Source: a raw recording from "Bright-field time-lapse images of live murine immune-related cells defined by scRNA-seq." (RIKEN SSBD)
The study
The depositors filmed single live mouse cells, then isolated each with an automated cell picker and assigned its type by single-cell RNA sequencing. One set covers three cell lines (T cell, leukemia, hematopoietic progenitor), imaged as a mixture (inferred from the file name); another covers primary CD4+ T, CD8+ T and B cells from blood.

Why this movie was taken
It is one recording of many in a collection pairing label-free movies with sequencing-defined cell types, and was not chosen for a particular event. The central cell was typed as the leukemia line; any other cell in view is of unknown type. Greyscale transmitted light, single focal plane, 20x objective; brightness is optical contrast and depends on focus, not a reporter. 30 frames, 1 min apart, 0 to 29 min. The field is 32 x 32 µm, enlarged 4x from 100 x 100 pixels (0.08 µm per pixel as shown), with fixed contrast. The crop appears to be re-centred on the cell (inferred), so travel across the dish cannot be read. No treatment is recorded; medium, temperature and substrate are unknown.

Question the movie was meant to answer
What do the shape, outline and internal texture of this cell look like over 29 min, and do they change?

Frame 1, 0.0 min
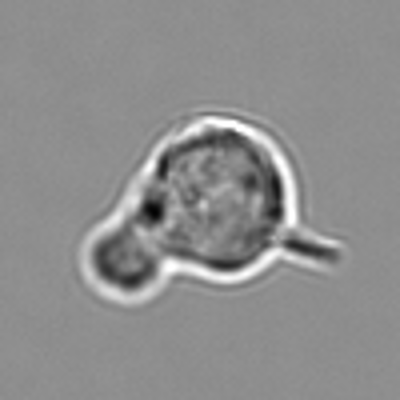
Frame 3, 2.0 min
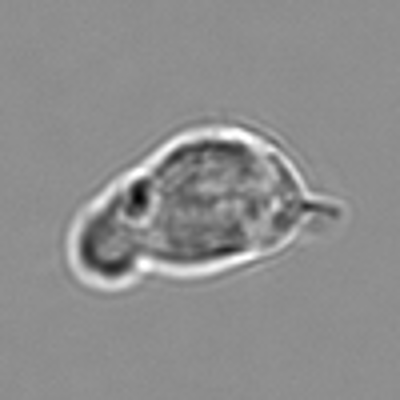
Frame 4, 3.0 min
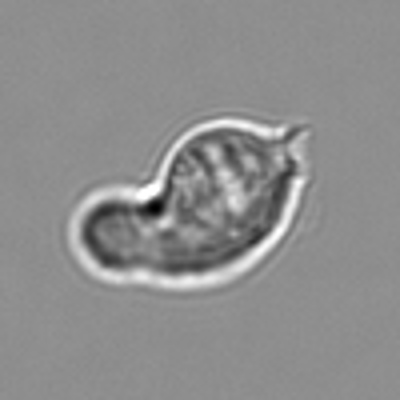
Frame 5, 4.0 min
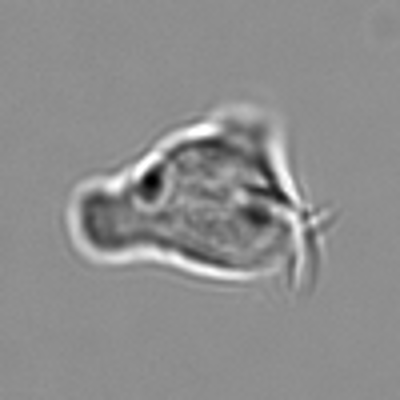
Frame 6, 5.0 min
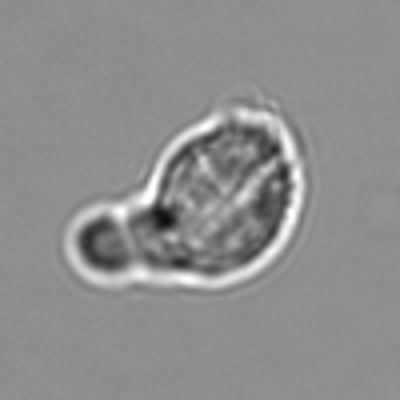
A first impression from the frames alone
A rimmed rod of stable size, about 3 by 1 µm, persists inside the cell. Seen: one very dense body is present in nearly every frame and merges with a dark band only at 8 min. It looks like a blunt rod or oblong at 10, 21, 23, 24 and 29 min and a compact disc at 25 and 28 min. It returns to a similar rod after the cell has been through strong shape changes. A pale rim follows its outline at 21, 24 and 29 min. It lies along the neck when near or in it (21, 26 min) but across the axis at 24 and 29 min, as a stiff particle turning in flow might. Established: mouse myeloid cells can form chitinase-like (Ym1) protein crystals, and phagocytes hold ingested rods in vacuoles. Inference: a crystal, an ingested particle or a bacterium in a vacuole fits better than a squeezed vacuole. The background mentions no inclusion. Focus could create part of the rim.

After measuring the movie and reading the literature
A dense inclusion rides beside a cell's tail-like lobe
In one filmed mouse leukemia cell, a single very dark body about 2 micrometres long stays near the base of the cell's tail-like lobe in all 30 frames; it does not keep a constant rod shape in the images, and what it is made of cannot be told from them.

What this body is cannot be settled here: there is no marker, no z-stack and no expression profile for the cell. The proposed constant 3 by 1 µm rod failed measurement, and its pale rim is not specific.

The cell keeps one rounded lobe on one side while the other side throws out ruffles and spikes, as a crawling leukocyte keeps a uropod behind an active front. That is an inference, since the crop follows the cell and travel is lost. One very dark body sits near the lobe's base in 30 of 30 frames, merging with a dark crescent only at 8 min. It lies a median 2.4 µm from the lobe, where a random interior point would lie 6.1 µm away, and is among the nearest quarter of positions in 27 of 30 frames. The place is measured; what holds it there is untested.

Its outline is usually about 1.9 by 1.4 µm, ranging from 1.3 to 2.95 µm long, with area varying by 21%; it is clearly elongated in 8 of 29 frames. A freely tumbling 2.5 µm rod should look about 2.3 µm long. A rod held at a tilt escapes that test. The outline bends at 24 min and has fainter ends at 23 and 29 min, which suits granules together or a soft vacuole. Against that reading, the 29 min outline is straight and blunt, and some shape change may be focus: length falls as the bright halo area grows (rho -0.43, uncorrected). Clipped blacks and about 3 by 6-8 original pixels prevent seeing facets or parts. Neither cropping nor enlargement could create a body that persists, but enlargement smooths its ends.

Dark bodies in other cells have similar rims, and a bright fringe is ordinary in bright field (established). Of three other leukemia cells, one has several comparable bodies, one has less distinct ones, and one has none that lasts; one T cell and one progenitor have none. A lone body kept at the lobe base was seen in this cell only.

The record mentions no inclusion and no paper was found. The nearest work opened shows endo-lysosomes at the uropod of T cells, with large vesicles in bright field after kinase inhibition; dendritic cells do likewise. Ym1 crystals exist in mice, but nothing here points to them. A large dense lysosome-like body or granule cluster is the best guess (0.55), an ingested particle the main rival (0.22). What is left as new is one unidentified, long-lasting inclusion in one cell.

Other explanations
1) One stiff ingested particle (debris, dead-cell fragment) in a vacuole, about 0.22. For: single, persistent, elongated in 8 of 29 frames. Against: median length below the free-tumbling prediction, though constrained tilt and focus could explain that.
2) Ym1/Ym2 or other protein crystal, about 0.07. For: Ym1/Ym2 crystals in mice are described as needle-like to rectangular plates, and intracellular ones are cited in alveolar macrophages. Against: no facets or points at this sampling (weak, since it could not resolve them); bent outline at 24 min; expression unknown.
3) Bacterium in a vacuole, about 0.03. For: size and occasional rod outline. Against: no free bacteria in fields viewed; wide and very dark for one bacterium (inference).
4) Pure focus artefact or neck fold, about 0.08. For: it abuts the bright cell edge in most frames from 0 to 13 min, the rim is generic, length tracks halo area. Against: from 14 to 29 min it is mostly 3-4.8 µm inside the outer halo boundary with a closed outline (2.4 and 2.7 µm at 27 and 28 min).
5) Clear fluid vacuole, about 0.05: could look dark at one focus; one plane cannot separate it.

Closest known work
NEAREST: PMC13503823 (opened, passages read): endo-lysosomes accumulate at the uropod of migrating mouse CD8+ T cells, and VPS34 or PIKfyve inhibition gives large vesicles there in bright field. Same: large body at the rear lobe, bright field. Differs: T cells, chemokine, markers, inhibitor-induced vesicles. Left as new: only one unidentified dense body lasting 29 min in one unlabelled leukemia-line cell.
PMC8184920 (opened, passages read): lysosomes localise to the uropod of migrating dendritic cells. Same: position. Differs: fluorescence, cell type.
PMC10945506 (opened, passages read): Ym1/Ym2 crystals in mice; cites intracellular crystals in alveolar macrophages. Same: a possible dense elongated inclusion. Differs: lung inflammation; no leukemia-cell inclusion in the passages read.
PMC9366555 (not opened, abstract only): Ym1 from macrophages and neutrophils.
PMC2752193 (not opened, abstract only): differentiated human HL-60 cells phagocytose bacteria.

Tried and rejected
Thresholds 45, 60 and 75: size depends on threshold. Line-profile widths: 2.0-3.0 x 1.0-1.4 µm in elongated frames; the 3.44 µm value at 25 min leaked into a neighbouring dark band and was discarded. The first sibling count also caught membrane crescents and lobe tips, so a check replaced it; plate3_86 crops there still include edges and lobe tips. The distance-to-edge filter removed no frame except 8 min, excluded by hand, so it is no stricter test. Fine-texture focus measure returned no value. Lobe distance excludes the lobe itself from the search, and the main lobe's side was set by hand; overlays agree by eye in 30 of 30 frames.

